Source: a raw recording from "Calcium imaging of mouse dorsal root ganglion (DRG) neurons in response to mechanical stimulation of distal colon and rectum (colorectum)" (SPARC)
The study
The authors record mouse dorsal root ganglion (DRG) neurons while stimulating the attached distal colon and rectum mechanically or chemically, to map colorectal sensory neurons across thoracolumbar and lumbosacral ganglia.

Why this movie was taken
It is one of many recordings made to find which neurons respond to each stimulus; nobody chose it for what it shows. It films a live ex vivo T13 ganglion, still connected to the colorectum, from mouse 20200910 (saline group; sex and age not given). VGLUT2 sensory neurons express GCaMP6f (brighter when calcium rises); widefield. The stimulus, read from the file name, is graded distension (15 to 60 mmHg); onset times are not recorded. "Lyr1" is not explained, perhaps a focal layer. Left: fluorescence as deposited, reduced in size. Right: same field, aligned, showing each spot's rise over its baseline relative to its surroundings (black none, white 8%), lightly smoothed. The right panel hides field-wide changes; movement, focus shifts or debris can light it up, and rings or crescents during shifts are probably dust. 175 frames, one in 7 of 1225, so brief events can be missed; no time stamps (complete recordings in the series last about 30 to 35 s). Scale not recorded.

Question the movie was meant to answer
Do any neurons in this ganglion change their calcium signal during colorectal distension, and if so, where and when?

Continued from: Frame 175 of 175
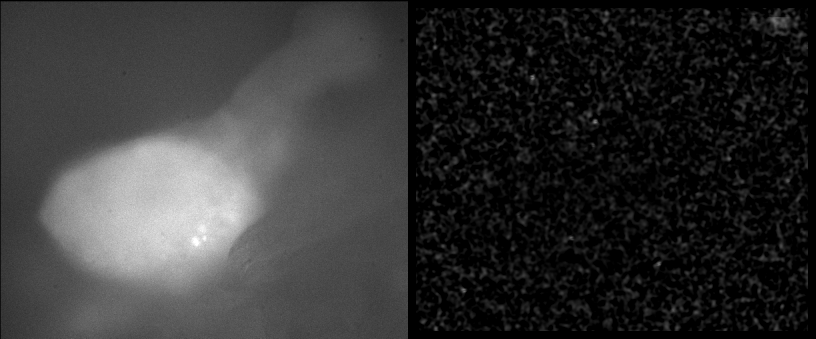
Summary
The ganglion holds sensory cell bodies. Tracing work finds most distal-colon afferents in L6 and far fewer at T13 [PMC11263295]. Stretch-evoked spikes normally admit calcium to the soma, and GCaMP6f brightens. Times assume about 0.2 s per frame.

The ganglion was pulled four times, at about frames 8 to 31, 40 to 64, 74 to 97 and 106 to 129, returning most of the way between pulls. Each lasted about 24 frames and went further than the last, from about a fifth to half the width of the second neuron's blurred soma. Two other recordings of this ganglion, and one from another mouse, shift at the same frames. A fluid-flow recording does not.

The solitary neuron held high calcium from frame 1, declined smoothly from about 45 and had lost most of the excess by 98. A small rise followed at 136 to 141. The second neuron, near the opposite margin, loaded from 42, peaked at 53 to 57, rose weakly near 70 and most strongly from 83 to 103, and was quiet by 109. A deep neuron opposite the trunk probably gained calcium from about 71 and kept it. A fainter deep patch beside it faded between about 20 and 60.

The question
Yes, neurons changed calcium, but none followed distension convincingly. The four pulls almost certainly mark the pressure steps, presumably 15, 30, 45 and 60 mmHg, though no pressure trace confirms this. The solitary neuron was loaded before the first and ignored all four. The second neuron began within about 0.4 s of the second pull, but fell before its release, fired at rest near 70, loaded about 1.8 s into the third, outlasted it, and stayed silent through the fourth. Published low-threshold afferents answer all four pressures and high-threshold ones every noxious pressure [PMC6513768]; it matches neither. The margin arcs, and probably the spot near the clustered neurons, rose and fell with the displacement itself, so they are most likely optical. Skipped frames, other depths and display saturation in the clustered neurons could hide responses.

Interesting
1. The ganglion's displacement acts as a built-in stimulus marker. The four graded steps are clear, and their link to pressure is a strong inference. Recording pressure with the movie would confirm it, and would let registration offsets date stimuli in other recordings.

2. The second neuron's bursts are real calcium changes: the largest rise is still there when the ganglion is back at rest, and the largest displacement adds little at that site. Spontaneous bursting, after-discharge or an ending inactivated by repeated stretch could explain them. Longer baselines, repeated steps in shuffled order and axonal recording would separate these.

3. The solitary neuron lost calcium over about 10 s while the deep one gained and kept it. Slow clearance, tonic firing or injury are possible, and for the deep cell a slow change of depth as well. Imaging several depths with a calcium-insensitive fluorophore would tell calcium from focus, and blocking spikes would test tonic firing.

